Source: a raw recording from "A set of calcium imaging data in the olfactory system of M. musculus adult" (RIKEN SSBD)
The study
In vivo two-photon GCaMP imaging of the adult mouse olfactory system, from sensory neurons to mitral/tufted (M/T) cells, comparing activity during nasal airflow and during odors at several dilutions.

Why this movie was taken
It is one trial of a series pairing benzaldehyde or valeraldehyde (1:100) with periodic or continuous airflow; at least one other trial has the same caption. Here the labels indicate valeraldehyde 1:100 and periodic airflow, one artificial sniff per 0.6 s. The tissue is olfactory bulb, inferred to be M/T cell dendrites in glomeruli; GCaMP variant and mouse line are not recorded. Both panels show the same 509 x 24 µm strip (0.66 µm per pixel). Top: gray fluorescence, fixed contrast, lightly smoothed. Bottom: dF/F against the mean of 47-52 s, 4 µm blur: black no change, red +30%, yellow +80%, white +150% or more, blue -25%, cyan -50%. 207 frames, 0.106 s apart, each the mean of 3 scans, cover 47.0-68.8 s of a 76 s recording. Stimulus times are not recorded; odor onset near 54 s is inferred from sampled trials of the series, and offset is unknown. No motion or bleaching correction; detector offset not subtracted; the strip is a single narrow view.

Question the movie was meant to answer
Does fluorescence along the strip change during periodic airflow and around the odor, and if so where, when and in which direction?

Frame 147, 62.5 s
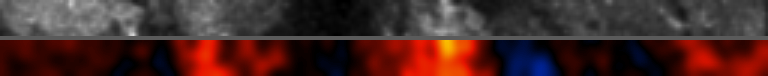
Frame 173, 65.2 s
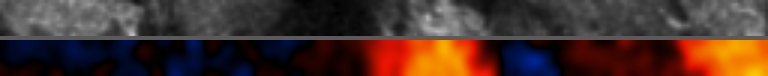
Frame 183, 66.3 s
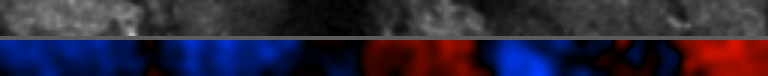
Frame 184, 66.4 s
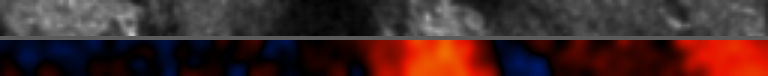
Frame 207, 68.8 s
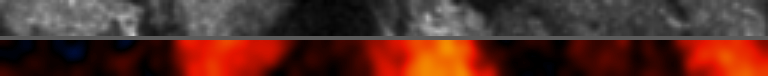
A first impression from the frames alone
Post-odor silence followed by stepwise recovery that overshoots. Seen: this glomerulus crests at about 105-120% during odor, then decays to baseline by 63.0 s and about -15% by 65.1 s with little sniff rhythm. Crests return at about 9%, 21%, 28% and 28% from 66.5 to 68.3 s, above the pre-odor mean of about 11%. Recovery on successive sniffs, about 4-5 s after offset, is more specific than passive calcium decay. Established: sensory neurons adapt and glomerular terminals receive GABA-B inhibition. Inference: muting wears off and exposes the airflow gain increase already present in other domains, so the same after-effect may only be delayed here.

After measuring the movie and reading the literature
Smell leaves one glomerulus briefly deaf to airflow
In one small unit of a mouse's smell center, activity fell below its starting level for about 3.6 to 5 seconds after one odor (3 of 3 trials) but not after another (0 of 3), and in both puffed-air trials it barely followed each puff before returning to a level above where it began.

The cause cannot be tested here: there is no terminal imaging, drug, blank trial or odor measurement. What follows is a real event in one glomerulus, probably one animal.

Before the odor, fluorescence in this glomerulus rises and falls with every artificial sniff. During valeraldehyde it more than doubles. It then sinks below its starting level, largely loses the rhythm and returns higher. In the main movie the sniff-averaged signal bottoms at -10%, outside its pre-odor range of -4 to +4%. Modulation drops from at least 18% to 7% and later reaches 28-29%. 'Silence' is too strong, since some rhythm remains.

The trough appears in 3 of 3 valeraldehyde and 0 of 3 benzaldehyde trials. In the two periodic trials odor onset differed by 1.27 s, yet the signal fell below baseline 6.98 s and recovered 10.58 s after onset in both. Recording drift would not move with the odor. Splitting the region, changing panel and subtracting the dim gap left the timing intact, and a scan of the whole strip found trough-then-overshoot only here.

Under continuous air (one trial) the glomerulus also sank, to about -16%, and regained baseline at 12.2 s. So sniff pulses are not required, and the 'steps' are sniffs sampling a gradual recovery. No overshoot appeared before that clip ended.

Several measurements limit the reading. The pre-odor rhythm is nearly shared across the field, and that of the left tuft weakens somewhat after odor. Subtracting the tuft shrinks the troughs to about -7% in both periodic trials without removing them. Response size does not predict the trough: G5 responds more yet pulses strongly soon after offset, and G3 responds less yet stays depressed.

The simplest reading is adaptation or hyperpolarization of the input neurons, removing airflow and resting drive. Reduced input can accompany mitral/tufted suppression, habituation has been placed in the periphery, and resting glomerular activity depends on airflow. Inhibition within the bulb, including GABA-B, remains open. Indicator decay is too fast and cannot give a later rise.

The overshoot is weaker evidence, 2 of 3 trials. Residual odor could re-excite recovering receptors. Late elevation also follows benzaldehyde, but there the rhythm weakens, which opposes 'the same after-effect, merely delayed'.

The likely source paper could not be opened, so whether it plots this trace is unknown. The nearest published pause I opened, 4.7 s after a puff, is in sensory neurons lacking OMP. What may be new is an odor-specific, repeatably timed pause in one glomerulus's airflow rhythm.

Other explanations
1. Residual odor reaching adapted, then recovering, receptors (25%; strong for the overshoot, and can coexist with the best explanation). For: G2 and G5 keep rhythms 2-5 times pre-odor, falling slowly in G5 (99 to 72%); G1's recovered rhythm leads the tuft by 45-68 ms, v 19-25 ms before and about 154 ms during odor. Against: G5 shifts the other way and shows no excess under continuous air. The tuft is an imperfect reference.

2. Inhibition or after-hyperpolarization inside the bulb, including GABA-B on terminals (20%). For: G3 is also depressed. Against: uniform field-wide inhibition does not fit, because G2 and G5 keep pulsing. Otherwise untested.

3. Passive indicator decay alone: rejected. Tau 0.5-0.7 s gives neither seconds below baseline nor a later rise.

4. Motion, focus, bleaching, averaging or display (under 5%). Tuft shift at most 0.07 um in all three valeraldehyde trials. Saturation at most 0.012%. Averaging 3 scans gives about 5.7 points per sniff, so single crest heights vary, but sinusoid fits and sniff-averaged traces agree. The clip begins at 47.0 s and ends at 68.8 s, so the plateau is cut off. One optical plane: out-of-focus light may supply part of the residual rhythm. Bleaching could deepen, not create, the trough.

5. Changed airflow after odor: unlikely, since G2 and G5 keep the rhythm; flow was not recorded.

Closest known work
PMC7198493 (opened): nearest. Isolated mouse olfactory neurons lacking OMP fire for 1.7 s to a mechanical puff, are suppressed for 4.7 s (n = 3), then return to basal; wild-type cells largely keep firing and recover swiftly, and PDE inhibition delays recovery in heterozygotes. Same: a seconds-long pause after strong drive. Differs: single sensory neurons, mutant, no overshoot. What is left as new: an odor-specific pause in the airflow rhythm of one glomerulus's presumed M/T dendrites in vivo, with a repeatable return time.

PMC4585128 (opened): M/T GCaMP2 odor responses fall after 30 s odor, recover over minutes, attributed to the periphery. Differs: tests later odor responses, not ongoing airflow rhythm.

PMC8059884 (opened): M/T suppression often accompanies reduced glutamate input; measured mainly during odor.

PMC13116878 (opened): resting glomerular activity depends on sensory spikes and airflow; no post-odor pause in passages read.

PMC3610170 (opened): offset responses in awake mice can follow sniff bursts; artificial sniffing argues against that here.

PMC6397952 (opened): concentration-decrement coding; no such pause in passages read. PMC8474650 and PMC3578271: abstracts only.

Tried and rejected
- Absolute dF/F from the gray panel: inflated by display offset; timing agrees.
- First registration failed on a library argument; redone in a check.
- Strict sniff counting: not required, 1 of 1 continuous trial.
- Dependence on response size alone: G5 contradicts it.
- Phase as a test of residual odor: G1 and G5 shift oppositely, so inconclusive.
- Trough-then-overshoot as a general property: the column scan finds it in G1 only, 2 of 6 movies. Troughs that do not return occur elsewhere: x 496-543 after valeraldehyde (periodic), x 544-671 after benzaldehyde.
- Behavior after 68.8 s, blanks, and other durations and concentrations: not testable.

